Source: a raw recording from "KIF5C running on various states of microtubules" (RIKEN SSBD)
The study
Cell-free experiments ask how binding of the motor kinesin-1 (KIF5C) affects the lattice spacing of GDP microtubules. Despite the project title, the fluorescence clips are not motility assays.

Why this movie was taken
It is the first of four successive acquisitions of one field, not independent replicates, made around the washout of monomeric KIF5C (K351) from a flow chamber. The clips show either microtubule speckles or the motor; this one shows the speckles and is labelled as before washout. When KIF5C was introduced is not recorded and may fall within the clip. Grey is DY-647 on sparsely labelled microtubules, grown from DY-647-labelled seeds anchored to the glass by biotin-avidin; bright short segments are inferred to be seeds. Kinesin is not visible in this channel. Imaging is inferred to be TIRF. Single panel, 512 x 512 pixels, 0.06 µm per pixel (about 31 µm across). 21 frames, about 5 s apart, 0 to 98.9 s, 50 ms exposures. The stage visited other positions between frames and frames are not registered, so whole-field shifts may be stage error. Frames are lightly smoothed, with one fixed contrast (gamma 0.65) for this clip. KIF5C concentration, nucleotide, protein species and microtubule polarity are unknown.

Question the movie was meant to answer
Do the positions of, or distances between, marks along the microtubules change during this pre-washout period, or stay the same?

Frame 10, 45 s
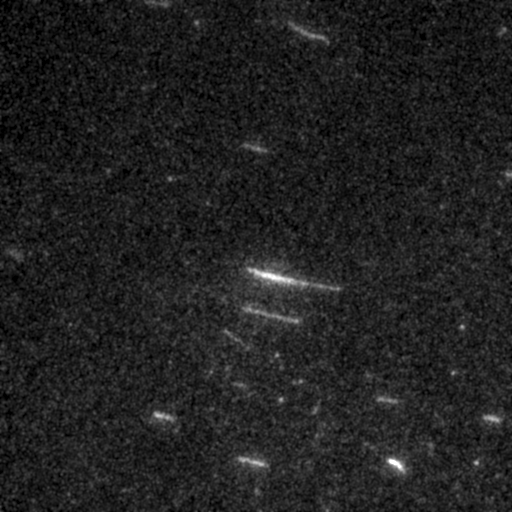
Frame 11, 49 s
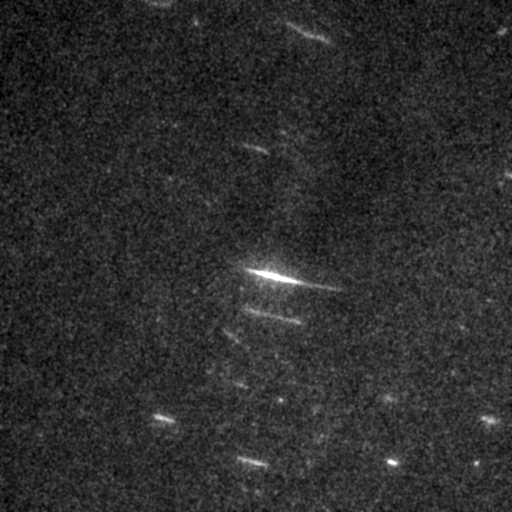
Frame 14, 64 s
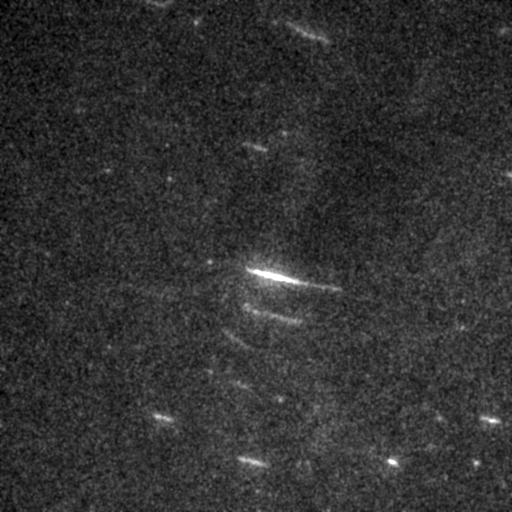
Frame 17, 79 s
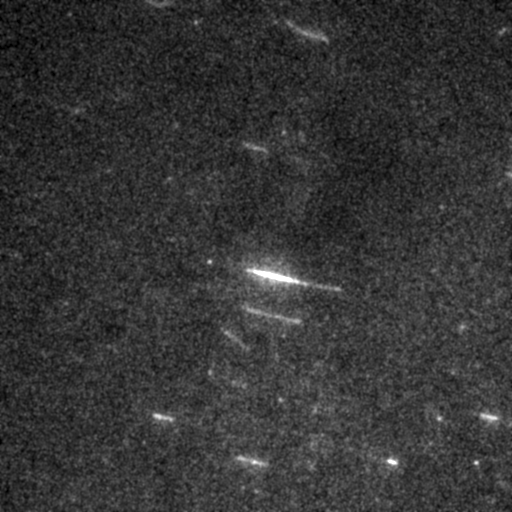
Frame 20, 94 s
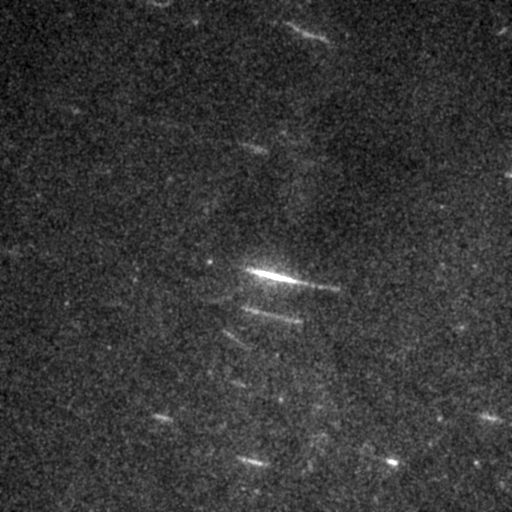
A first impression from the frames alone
A bent seed loses one end in a single 5 s step as the background jumps, while its other end stays anchored. Seen: up to 45 s the seed is elongated and tilted more steeply than most filaments, and its tail varies in curvature and visibility. At 49 s only a compact spot remains at the place of its bright head, and the tail does not return by 99 s. The notes measured about 1.7 to 0.7 µm and half the signal lost. Inference: a stabilised seed should not depolymerise a micrometre in 5 s and then stop. Breakage at a bend or defect, or a lasting lift of the tail, fits better. Strain from a newly bound motor expanding a pinned, curved lattice is a less likely but interesting cause, because expansion would load a microtubule fixed at several points.

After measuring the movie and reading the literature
A bent microtubule seed permanently loses one end
One of 11 microtubule pieces in view, a bright bent one, loses its free end between two frames 5 seconds apart and never regains it, and a second piece vanishes about ten seconds later; breaking or pulling off during a disturbance of the chamber is the simplest reading, but the cause was not tested.

The cause cannot be tested with these files: there is no record of fluid entry, no buffer-only control, no epifluorescence and no motor channel for this period. What can be shown is the event. One of 11 seeds or filaments, a bright bent one, loses an end. It is about 1.4-1.9 µm long and tilted at 26-35° in frames 1-10; from frame 11 only a stub of about 0.8-1.1 µm remains. The tail is present in 10 of 10 early frames and absent in 11 of 11 later ones. The held end keeps its position, and its signal on unclipped pixels is unchanged.

Image handling does not explain it. These are single unprojected frames; the light smoothing cannot remove a micrometre of signal, and whole-field shifts are under a pixel. Another seed keeps its length and signal and a nearby spot keeps its width. Clipping limits the brightness figures but not the tail, which goes to background. Sampling every 5 s hides the process itself. In the later clip of this field the tail is missing in 50 of 50 frames.

The step falls in the same interval as a sudden, uneven background rise, which I infer marks solution entering. A straight seed 4 µm away blurs, reappears and is gone within 15 s, and another doubles in brightness. Both losses fall in frames 10-13; there are none among 11 objects before, nor among 9 in the later clip. Two events, noticed afterwards, are weak statistics.

The best account is mechanical separation of a loosely held part. Several measurements count against a neat version of it. Nine of 11 objects kept their ends. One bent and one straight seed were lost, so the data do not show that bending matters. The tail was already dimmer in frames 6-10, which would suit loosening or lifting. The detached piece was not seen, and the target may be a doublet.

A lifted tail remains possible but was not glimpsed in 61 of 61 later frames. Depolymerisation would need at least half a micrometre in under 5 s and then a stop. Kinesin-driven strain has no positive evidence, and bound, non-moving Klp2 did not break microtubules, although that is another kinesin.

Breakage of held microtubules at bends is published (PMC13159159), as is washing out of unattached seeds. The probable source paper could not be opened. The practical lesson is narrow: in this field, a piece that shifts or loses an end during the disturbance should not serve as a position mark.

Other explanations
1. Tail still attached but lifted out of the evanescent field: about 12%. For: the tail was already dimmer in frames 6-10 than 1-5; seed 490 doubles in brightness, so height changes do occur. Against: no tail in 61 of 61 later frames (11 + 50), and the halo beside the seed falls at the same step (0.070 to 0.040 and 0.044 to 0.022). The halo test is imperfect because background and clipping also changed, and a tail held far from the glass would be invisible in both.
2. Second seed, overlapping or end to end, washed off: inside the best explanation, perhaps a third of it. For: high brightness and two angles. Against overlap along the whole stub: held-end signal unchanged on unclipped pixels.
3. Lattice expansion by newly bound K351 straining a pinned curved seed: about 4%. For: motor arrival could coincide. Against: motor arrival is unrecorded; a straight seed was lost too; the distal part varied in position, so was probably not pinned at both ends; no breakage with bound, non-moving Klp2 in AMPPNP (PMC7611741; a different kinesin).
4. Depolymerisation: about 5%. Needs roughly 0.5-1 µm in under 5 s, then a stop with the stub still present 18 min later.
5. Light-induced weakening then break: about 6%, untested. Simple bleaching would not remove one end in a step.
6. Drift, focus or display artefact: about 3%; the controls did not change.

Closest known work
Nearest: PMC13159159 (opened, passages): microtubules held by biotinylated seeds break at regions of high curvature during kinesin-driven buckling. Same: breakage at a bend next to a held part. Differs: non-stabilised GDP lattice, active motors on the surface. What is left as new here: at most one example in an inferred seed during a disturbance of the chamber, with the cause untested.
PMC7611741 (opened, passages): motors break non-stabilised GDP microtubules; no breakage with Klp2 plus AMPPNP; non-attached seeds are washed out by flow. Differs: walking motors, GDP shaft rather than seed.
PMC10022682 (opened, passages): review; static kinesin-1 binding expands the GDP lattice by about 1.6 Å per tubulin. No breakage of bent seeds by expansion in the passages read.
PMC7280784 (not opened, abstract): lattice damage by mechanical stress and its repair.
PMC6053307 (not opened, abstract): microtubules soften above a critical strain.
PMC5937683 and PMC4620915: tried, not in the open collection.

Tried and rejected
A check object boxes were misplaced for the target and several controls; those values are discarded and replaced by a check.
Thermal-hinge argument: the 42 nm distal variation as proof of a broken hinge. Rejected, because loosely held seeds vary similarly and short-microtubule stiffness is uncertain.
Annular halo test (0.026 to 0.001) includes part of the tail; replaced by the side-only test in a check.
New spot at (440,419) as the broken piece: unproven; gained signal 5.4 against 45.4 lost, and it appears one frame late.
Earlier tail measurement in the after-wash clip used a rough 2 px offset; repeated with registration, same result.
Between the two clips other seeds also changed: left163 is displaced along its length and up255 has no signal at its old site (a faint object lies nearby). When this happened is not recorded, so it is not used as evidence for this step.
Source-paper searches by title and construct did not return it.

